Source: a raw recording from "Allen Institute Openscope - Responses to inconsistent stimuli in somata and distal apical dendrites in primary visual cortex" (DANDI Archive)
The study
Mice were habituated to head-fixation on a running disc and to repeating visual stimuli with consistent features. Inconsistent events were then introduced during two-photon calcium imaging of pyramidal neurons in primary visual cortex, in one of four planes (cell bodies or distal apical dendrites, layer 2/3 or layer 5). The study asks how each compartment responds to pattern-violating stimuli and how this changes with experience.

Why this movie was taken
It is one recording of many (50 sessions, 13 mice), not chosen for what it shows; it may be uneventful. Awake female mouse 411400 (Rbp4-Cre_KL100;Camk2a-tTA;Ai93, 83 days old), session 2 of 6; distal apical dendrites of layer 5 neurons, 20 µm deep. GCaMP6f brightens when calcium rises with activity. Left: fluorescence, fixed contrast. Right: dF/F against each pixel's median in this clip, 0% (black) to +53% (white), dim pixels damped. Squares flow leftward at 50 degrees/s throughout; 25% reverse direction from 12.5 to 14.5 s. Recorded running speed is 0 cm/s throughout. The clip spans 0 to 47.47 s in 160 frames, about 0.3 s each (9 raw frames averaged, so brief events are blurred); pixels 1.04 µm. Motion-corrected by the authors, slightly smoothed; bleaching uncorrected; view may be rotated or mirrored.

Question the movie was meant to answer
Does dendritic fluorescence change during the clip, where, and does any change relate to the inconsistent flow?

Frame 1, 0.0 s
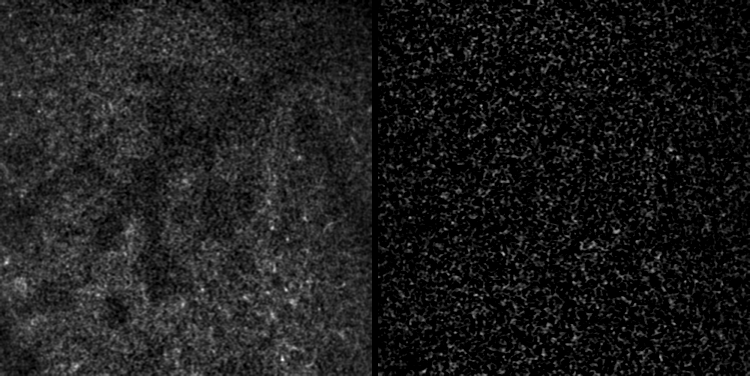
These are the distal apical tufts of layer 5 pyramidal neurons, thin dendrites ending in layer 1 about 20 µm below the surface of visual cortex, far from their cell bodies. In other work, tufts receive long-range feedback from higher cortical areas and thalamus, under control of dendrite-targeting inhibition, while feedforward visual drive arrives mostly nearer the soma. Calcium enters through NMDA receptors and voltage-gated channels during local dendritic spikes, or when somatic spikes propagate back up the trunk, and GCaMP6f reports that entry. If tufts compare expectation with input, reversing a quarter of the squares at 12.5 s might change their calcium; the steady leftward flow before it is the baseline.

At this moment the mouse is still, the flow is consistent, and the tufts are mostly quiet. Resting GCaMP6f gives a dim mesh of unresolved neurite, with scattered bright puncta and a few short segments that are probably dendrites crossing the plane; the darker bands are probably blood vessels or their shadows. The dF/F map is mostly fine speckle spread across the field, as expected from photon noise. One small cluster is slightly brighter, but a single frame cannot separate weak local calcium entry from noise. No branch is clearly active.

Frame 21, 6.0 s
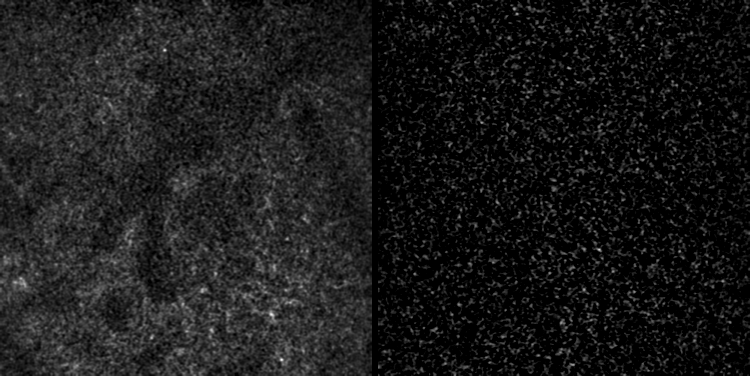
The layer 5 tufts are mostly quiet during consistent flow but already produce brief, selective calcium events, most of them within single segments. Compact segments roughly 15 to 25 µm long flash at 0.6 and 1.2 s, and a pair at 2.4 s, each gone within a frame or two. Their sharp rise fits a dendritic spike or back-propagating burst in a branch that dips through the plane, although single-frame flashes are hard to separate from small focus shifts.

The strongest grouped event comes at 4.2 and 4.5 s, when a curved dendrite roughly 40 µm long and a bright spot about 75 µm away, with a faint process, rise together. Two frames of shared activity suggest one tuft carrying a spike or burst, though no branch joins them. Another compact spot follows at 4.8 and 5.1 s and is back near rest by 6.0 s; local synaptic calcium entry there is possible. A short row of spots at 3.9 and 5.1 s stays near the noise.

The field-wide rise and fall of speckle is nearly equal in vessel shadows and dendrite-rich tissue, so it is a diffuse background change, not shared tuft activity. Any effect of the reversal must stand out from these spontaneous events.

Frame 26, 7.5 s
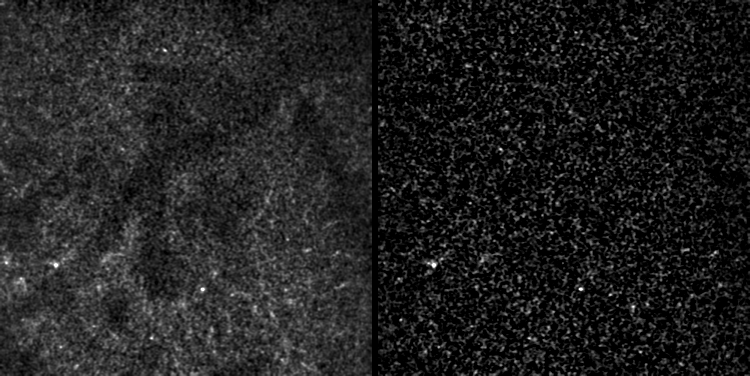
One small site in the layer 5 tufts now stays active for over a second, the most sustained calcium signal so far. It is the same spot that was active at 4.8 to 5.1 s. It is near baseline at 6.0 s, rises by 6.3 s, dips at 6.9 s, brightens again at 7.2 s and is still raised at 7.5 s. GCaMP6f usually decays within several hundred milliseconds, so the second rise suggests renewed calcium entry, probably from repeated synaptic input or local dendritic spikes, or from somatic spikes travelling up the trunk. Persistence over five frames argues against photon noise; axial movement could still shape the dip and rebound.

The signal stays within roughly 10 µm, a spot with a short extension, so it is probably a dendritic segment or a branch crossing the plane. A second, distant punctum brightens at 7.2 and 7.5 s, but nothing visible links the two. A short segment flashes only at 7.2 s and remains uncertain. Most of the tufts stay quiet. Because the flow is still consistent, this activity cannot be a response to the reversal.

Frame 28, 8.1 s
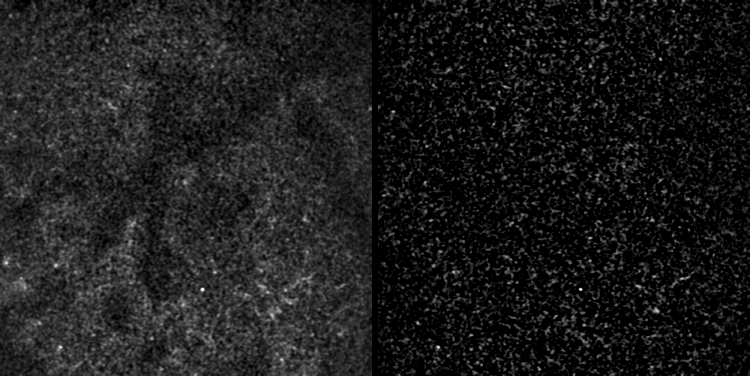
The active site from 7.5 s now returns to rest. Its spot and short extension shrink to a small punctum at 7.8 s, and by 8.1 s the dF/F signal is gone. This fits calcium being pumped out and buffered once entry stops, with GCaMP6f releasing it over a few hundred milliseconds. The extension fades before the spot, perhaps because its signal was weaker and reached the noise sooner.

The second, distant punctum stays bright through 8.1 s, so the two sites are not switching off together, which argues against one shared event. It may have renewed calcium entry, but a spine or varicosity moved into focus could look the same.

At 8.1 s a few short segments brighten elsewhere, one a thin line roughly 20 to 30 µm long, probably dendrite. The resting mesh keeps its contrast while the diffuse background drops, so a large focus shift is unlikely, but one weak frame cannot establish activity. The flow remains consistent.

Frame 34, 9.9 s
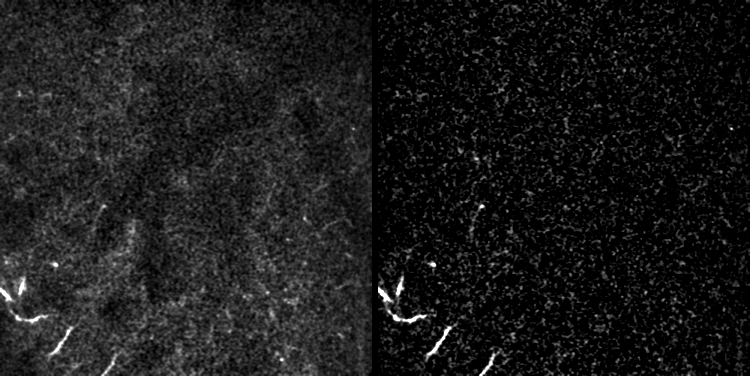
A group of layer 5 tuft branches now becomes strongly active together, by far the widest event so far. Near one corner, the segments are at rest at 9.3 s, appear faintly at 9.6 s and exceed the top of the dF/F scale at 9.9 s, with another oblique branch joining; together they span roughly 120 µm. Shared onset suggests one neuron's tuft weaving through the plane, with widespread calcium entry through a dendritic calcium spike or back-propagating spike burst. In sparsely labelled V1 layer 5 neurons, tuft transients are mostly shared across branches and branch-specific ones are rare (PMC6974354). Coactive neighbouring neurons remain possible, since no continuous tree is visible. The little-changed mesh argues against a focus shift as the main cause.

The spot with a short extension that was active around 7.5 s brightened again at 9.0 s, before the branches, and stays raised, so it may be separate. Two distant segments flash at 9.6 s, one of them roughly 30 µm long and as bright as the branches, and vanish by 9.9 s. That is quick for GCaMP6f decay, so movement may contribute. Most of the field stays quiet. The reversal is still over two seconds away, so it cannot be the cause.

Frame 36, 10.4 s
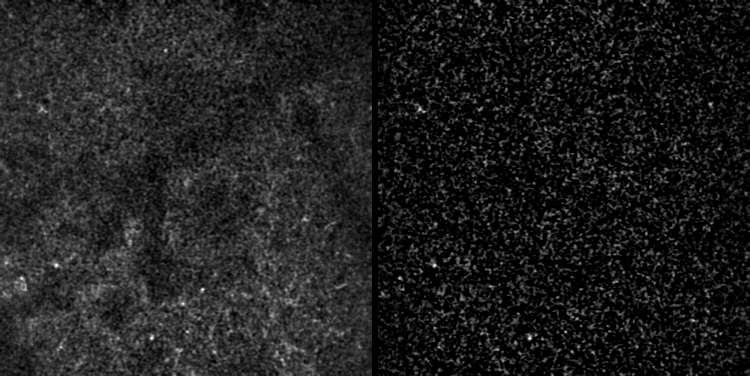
The layer 5 branches that were strongly active at 9.9 s return to rest within about half a second, so this was one brief event without sustained calcium entry. At 10.2 s the same segments are still traceable but much fainter, brightest at the corner, and by 10.4 s none stands out from the noise. Once entry stops, pumps and buffers lower calcium and GCaMP6f releases it; after a short spike burst in hippocampal dendrites its signal halves in roughly 0.3 s (from the ratio in PMC5138832), which fits this fall.

The branches rise and fade nearly together, which strengthens the case for a shared burst or dendritic spike in one tuft, although coactive neighbours are not excluded. The spot with a short extension follows its own course: it is weak at 10.2 s and stands out again as a punctum at 10.4 s, after the branches have gone, so it probably has separate input. The resting mesh keeps its contrast, so a focus shift need not explain the loss. The few remaining puncta are weak. All this precedes the reversal, showing that strong tuft events also occur during consistent flow.

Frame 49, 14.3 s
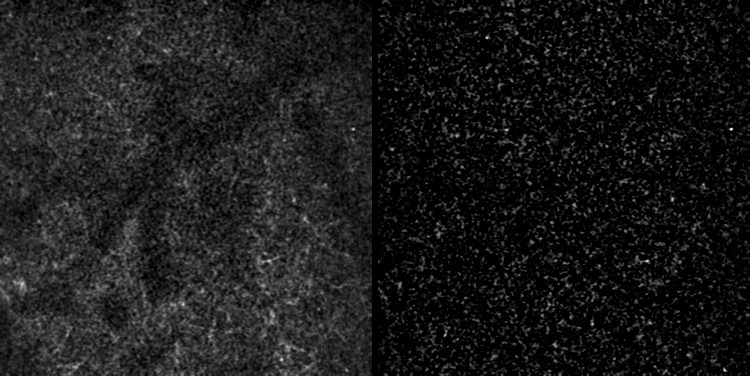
The layer 5 tufts show no widespread calcium response to the reversal so far. Most branches stay at baseline through 14.3 s, with only local signals resembling those seen during consistent flow.

The clearest event is a thin, straight dendritic segment, brightest over about 20 µm with a fainter extension, which is active at 12.5 s and absent by 12.8 s. Its sharp rise probably reflects a dendritic spike or a back-propagating burst. It peaks at reversal onset, but part of it is already faintly raised at 12.2 s, in the frame before the flow changed, so the reversal probably did not start it. At 12.8 s a short segment roughly 15 µm long and another small site flash for one frame. These do follow the onset and could be a sparse response, but isolated flashes of this kind also came before it.

A small punctum some tens of micrometres from the first segment brightens at 12.5 s and remains detectable through 14.3 s, though weaker at 13.7 s. It was already raised at 9.9 and 10.2 s, so it recurs without the reversal; repeated synaptic input is possible, and a spine or varicosity in better focus could look similar. The recurring spot with a short extension also brightens at 12.5 s. Short segments at 13.7 and 14.3 s are near noise.

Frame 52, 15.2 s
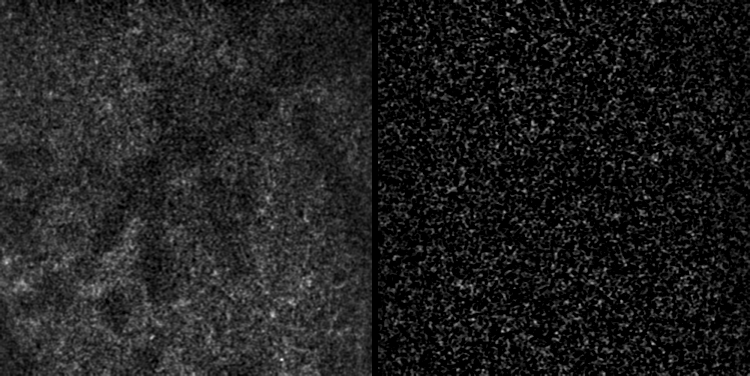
The layer 5 tufts stay mostly quiet as the reversal ends at 14.5 s, and no shared signal marks either the last of the inconsistent flow or the return to uniform flow. The weak segments seen at 14.3 s fade by 14.6 s.

One dendritic segment, roughly 20 µm long, brightens at 14.9 s together with a punctum about 20 µm beyond its end, so both may belong to one branch carrying a dendritic spike or back-propagating burst. It is absent at 14.6 and 15.2 s. The timing could fit a response to the flow change, but similar flashes occurred during consistent flow, so chance is an equally good explanation.

Elsewhere, a lone punctum stays raised from 14.3 to 14.9 s and is then lost, perhaps local synaptic calcium entry; the same punctum was active near 11 s, before the reversal. At 15.2 s speckle rises across the field, but by nearly equal amounts in vessel shadows and dendrite-rich tissue while the mesh keeps its contrast, so it is diffuse background rather than a shared tuft response.

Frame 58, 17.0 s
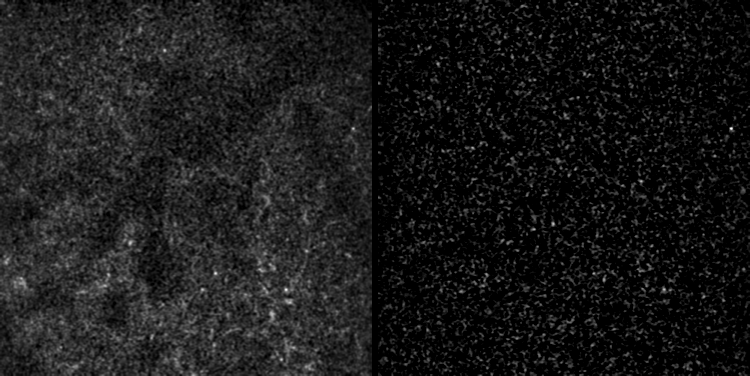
The layer 5 tufts remain locally active after uniform flow resumes, still without a shared response. The punctum that was raised from 12.5 to 14.3 s returns at 15.5 s, peaks around 15.8 s and stays detectable through 17.0 s. That outlasts a single GCaMP6f transient, so a spine or varicosity probably receives repeated synaptic input, although one held in better focus would look similar. Because it is active before, during and after the inconsistent flow, it does not track it.

Two short segments, roughly 10 to 20 µm long and about 40 µm apart, light up together at 16.7 s. Shared timing suggests two parts of one tuft carrying a dendritic spike or back-propagating burst, but no visible branch joins them, and coactive neighbours are possible. Both are gone by 17.0 s, quick for GCaMP6f decay after a strong signal, so a small movement may have hastened the loss, although the resting mesh shows no clear change.

This flash comes about 2 s after the reversal ended and involves few branches, making spontaneous activity likelier than a delayed response.

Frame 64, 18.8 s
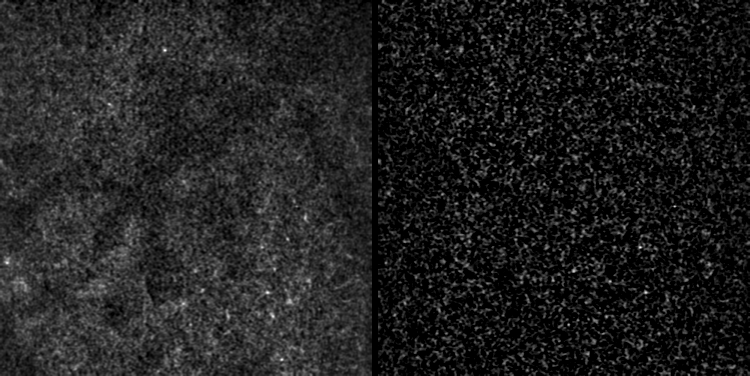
The layer 5 tufts fall almost silent under steady flow, with no branch-length calcium signal in any frame from 17.3 to 18.8 s. The punctum that had stayed raised since 15.5 s weakens at 17.3 s and is lost by 17.6 s, as expected if its calcium entry stopped and GCaMP6f released its calcium. Another small punctum is detectable at 17.6 and 17.9 s, then fades; it is probably a spine or varicosity with weak local entry, but it is close to the noise.

At 18.8 s the dF/F speckle rises over nearly the whole field, and the dark bands brighten as much as the dendrite-rich tissue, as at 15.2 s. Tufts activated together should brighten along their branches, and none do, so this is a diffuse background change rather than shared activity. The few sharp puncta that stand out then remain uncertain. More than four seconds after the reversal ended, no delayed tuft response is evident.

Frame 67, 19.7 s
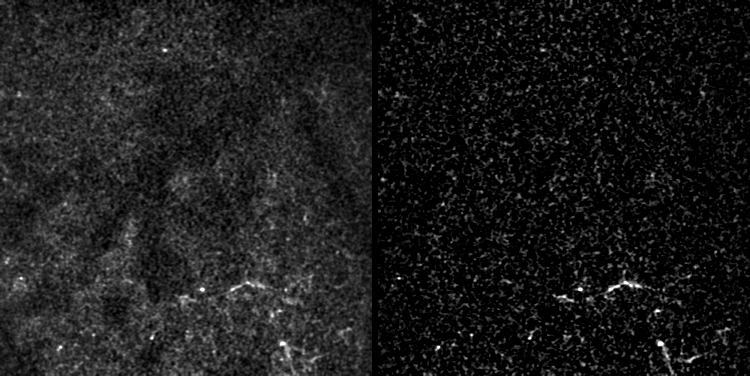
Several layer 5 tuft branches now become active together, the widest event since 9.9 s and a sharp break from the near silence before it. At 19.4 s only two compact puncta stand out clearly, one beside the future active branches and one over 200 µm away; by 19.7 s a curved dendrite roughly 45 µm long, a shorter segment in line with it, and a bright spot with branches nearby have all brightened, along with scattered puncta. The curved dendrite and the bright spot are the ones that rose together at 4.2 and 4.5 s, so the same branches have been recruited again.

Repeated joint onset strengthens the case for one neuron's tuft dipping in and out of the plane while a dendritic calcium spike or back-propagating burst opens voltage-gated channels along it. No continuous tree is visible, so neighbouring neurons driven together remain possible. The early punctum may be local synaptic input, but the distant punctum rose with it, so it cannot be read as the trigger.

The bright, selective branches favour real calcium entry over refocusing. Uniform flow resumed over five seconds earlier, and the same branches were active before the reversal, making spontaneous activity likelier than a delayed response.

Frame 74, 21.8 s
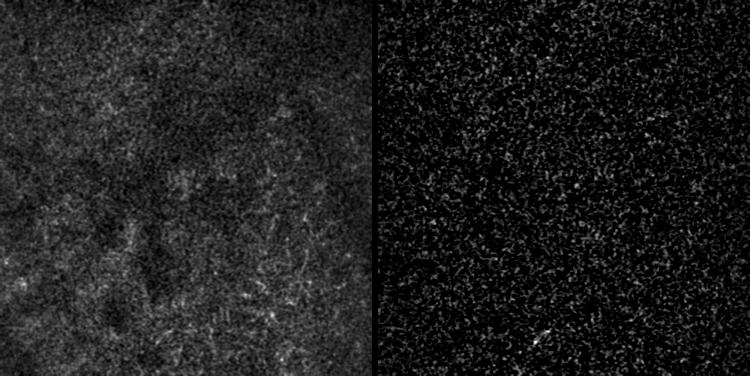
The layer 5 branches active at 19.7 s return to rest within about 0.6 s, so this was another brief calcium event rather than sustained tuft depolarization. At 20.0 s the curved dendrite is still traceable but much dimmer, the segment in line with it is nearly lost, and the bright spot with branches has shrunk to a punctum; by 20.3 s no branch stands out. Their near-parallel fall fits calcium clearance after one shared burst or dendritic spike. The punctum beside the curved dendrite, already raised at 19.4 s, stays bright at 20.0 s. That could be partly separate local input, but another punctum over 100 µm away also stays raised, so compact structures held in better focus, or processes running vertically through the plane, fit as well.

The tufts then stay quiet through 21.5 s. At 21.8 s a segment roughly 20 µm long brightens close to a punctum active at 19.7 s. It is probably a dendrite with brief calcium entry, since the resting mesh shows no clear change, but one frame leaves movement possible. Neither change tracks the reversal, now seven seconds past.

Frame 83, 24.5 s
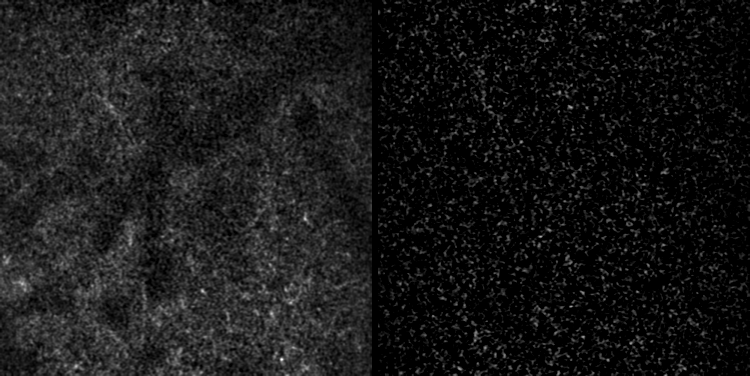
The layer 5 tufts show no strong branch-length calcium event over this interval, until a dendrite begins to brighten faintly at its end. The segment seen at 21.8 s shrinks to a faint punctum by 22.1 s. At 22.7 s several compact puncta brighten together, some over 100 µm apart, with no connecting branches. They include the recurring spot and two puncta that were also raised together at 7.8 and 20.0 s. They could be spines, varicosities or vertically running dendrites receiving calcium together. However, some are already visible in the fluorescence image at 22.1 s, and repeated joint brightening of compact structures so far apart, without their branches, fits a small axial shift at least as well. A few stay weakly raised at 23.3 s and are lost from the dF/F map by 23.6 s.

At 24.5 s a thin dendrite becomes traceable in the fluorescence image, with a faint, broken dF/F line along it. The mesh elsewhere keeps its contrast and only the diffuse background drops, so weak calcium entry into this branch is at least as likely as refocusing. Ten seconds after the reversal ended, nothing here points to a delayed response.

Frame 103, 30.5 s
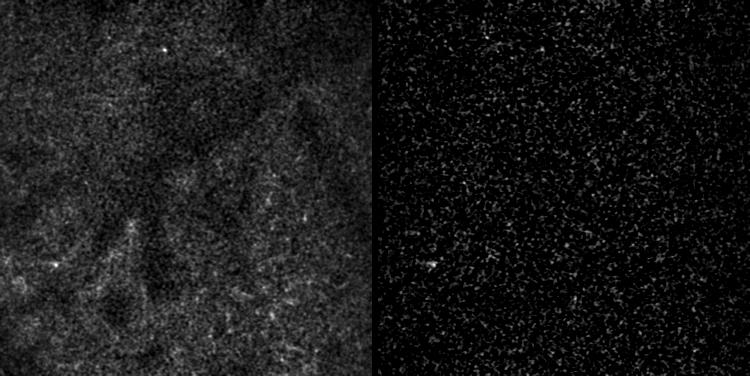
A single layer 5 dendrite becomes strongly active at 24.8 s, one of the largest signals of the clip. The thin branch that was faint at 24.5 s now exceeds the top of the dF/F scale along roughly 90 µm, with a forked end, while a distant spot at the field edge lights up too. By 25.1 s it is a faint trace, and then it is gone. The faint start, strong peak and residual trace fit calcium entry and GCaMP6f decay, probably from a dendritic calcium spike or back-propagating burst; the unchanged mesh argues against refocusing.

Smaller events follow under steady flow. Puncta flash at 25.1 s, three compact segments near one edge at 26.0 s, and another group of short segments at 29.9 s, which is weaker by 30.2 s. The recurring spot with a short extension brightens at 29.3 s and again from 30.2 to 30.5 s, probably from local synaptic input or a dendritic spike.

One punctum is bright in fluorescence for several seconds up to 30.5 s yet barely raised in dF/F, so slow refocusing fits better than prolonged calcium entry. Ten to sixteen seconds after the reversal, all this is probably spontaneous.

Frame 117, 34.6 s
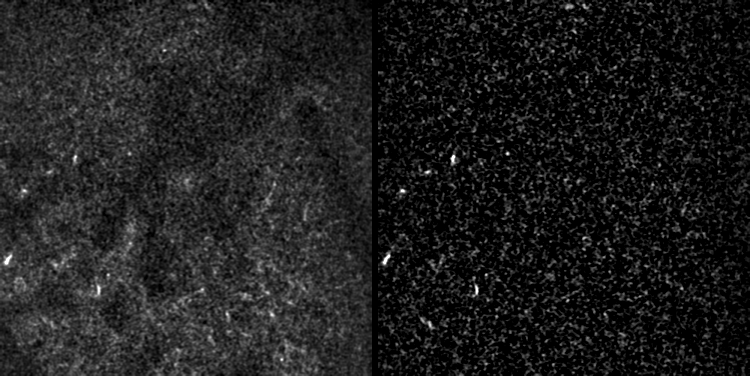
Several short stretches of layer 5 tuft become active together at 34.6 s. Six compact segments and puncta on one side of the field, up to roughly 200 µm apart, rise from baseline at 34.0 s, and the brightest reach the top of the dF/F scale. One neuron's tuft crossing the plane repeatedly could produce this during a dendritic calcium spike or back-propagating burst, but no branches link the sites, so coactive neighbours remain possible. The resting mesh away from the sites shows no clear change, so a large focus shift is unlikely, and the strong, clustered signals favour calcium entry.

The recurring spot strengthens at 31.0 s, with its extension still visible, and fades by 31.9 s, after more than a second of activity. Several other puncta rise with it at 31.0 to 31.6 s. Because the mesh contrast is unusually strong at 31.3 s, better focus probably helped reveal them, so the spot's signal is only partly certain.

The pair of short segments active at 29.9 s returns at 31.6 and 33.7 s, separated by quiet, so one branch is probably being recruited repeatedly. Twenty seconds after the reversal, these events are probably spontaneous.

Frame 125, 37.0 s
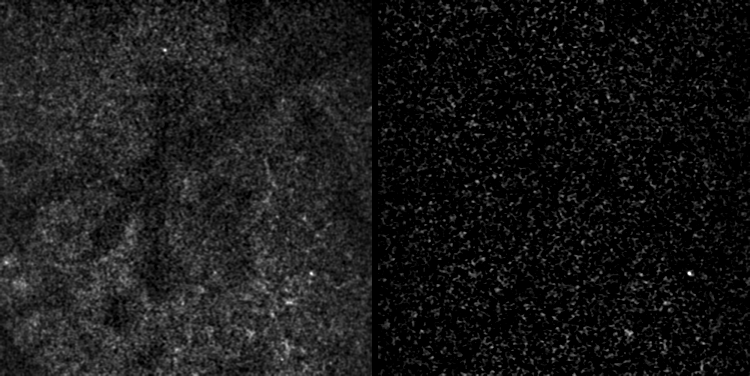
The layer 5 tufts produce two further short, clustered events during steady flow. At 36.1 s three compact sites become active near one corner, and the brightest is still fading at 36.4 s; at 36.7 s four short, partly branched segments light up there, within roughly 80 µm. A Y-shaped one lies almost exactly where the brightest earlier site was, so calcium may have entered the same dendrite again, but the other sites differ. Two dendritic spikes or back-propagating bursts, in different tufts or in parts of one, could explain this; movement exposing different stretches of active branches is another possibility.

By 37.0 s only a faint trace remains at the Y, with one separate bright punctum nearby. The sites active at 34.6 s were nearly lost by 34.9 s, when a distant spot lit up alone and stayed raised at 35.2 s, outlasting them. Loss of strong signals within one frame is at the fast end for GCaMP6f, so movement may have helped, although the resting mesh shows no clear change. More than 20 s after the reversal, this activity is probably spontaneous.

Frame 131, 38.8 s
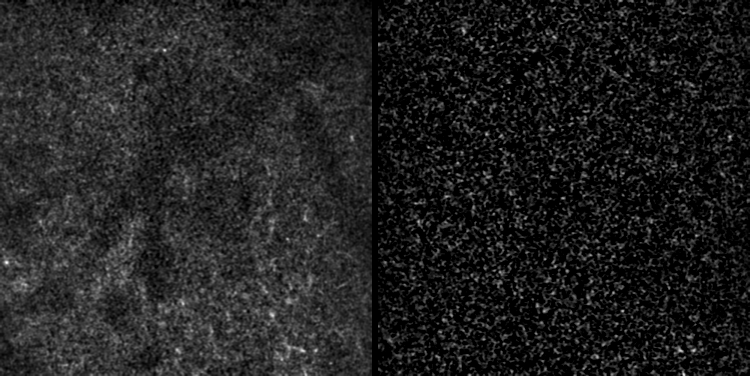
Another small group of layer 5 tuft branches becomes active together at 37.6 s, in a different part of the field from the 36.7 s cluster. A straight dendrite roughly 30 µm long, a shorter segment at the field edge and a very bright spot about 10 µm across all rise from baseline within one frame. Shared onset suggests a dendritic spike or back-propagating burst in one tuft, though no branch joins them and coactive neighbours remain possible. At 37.9 s the straight dendrite is a faint trace and the spot a punctum; by 38.2 s all are lost. This graded fall fits calcium clearance and GCaMP6f decay, making real entry more convincing here than at 34.6 s.

A distant punctum stays raised from 37.9 to 38.5 s, perhaps through local synaptic input. The 37.0 s punctum is gone by 37.3 s. At 38.8 s the pair of short segments seen at 29.9, 31.6 and 33.7 s is visible again with modest dF/F, probably weak renewed calcium entry in that branch; the field-wide speckle that rises with it is diffuse background. With uniform flow restored 23 s earlier, these events are probably spontaneous.

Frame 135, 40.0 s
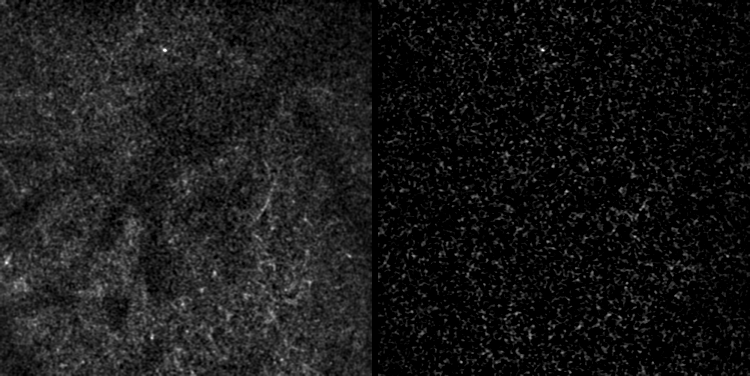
The layer 5 tufts stay quiet at branch scale, with one punctum the main exception. It is faintly visible in fluorescence at 38.8 and 39.1 s, then stands out in dF/F from 39.4 through 40.0 s. Three successive raised frames argue against photon noise and outlast a single brief GCaMP6f transient, so a spine or varicosity may be receiving repeated synaptic input. Because it was already visible at rest and no branch lights up with it, a compact structure moving into better focus would look the same.

Other puncta are raised for single frames, including a close pair at 39.7 s that is gone by 40.0 s, and remain uncertain. At 40.0 s a thin, curved dendrite becomes traceable in fluorescence with only a faint, broken dF/F trace. The rest of the mesh keeps its contrast, and a dendrite that looked like this at 24.5 s became strongly active in the next frame, so weak calcium entry is at least as likely as refocusing. None of this, 25 s after the reversal, suggests a lasting tuft response.

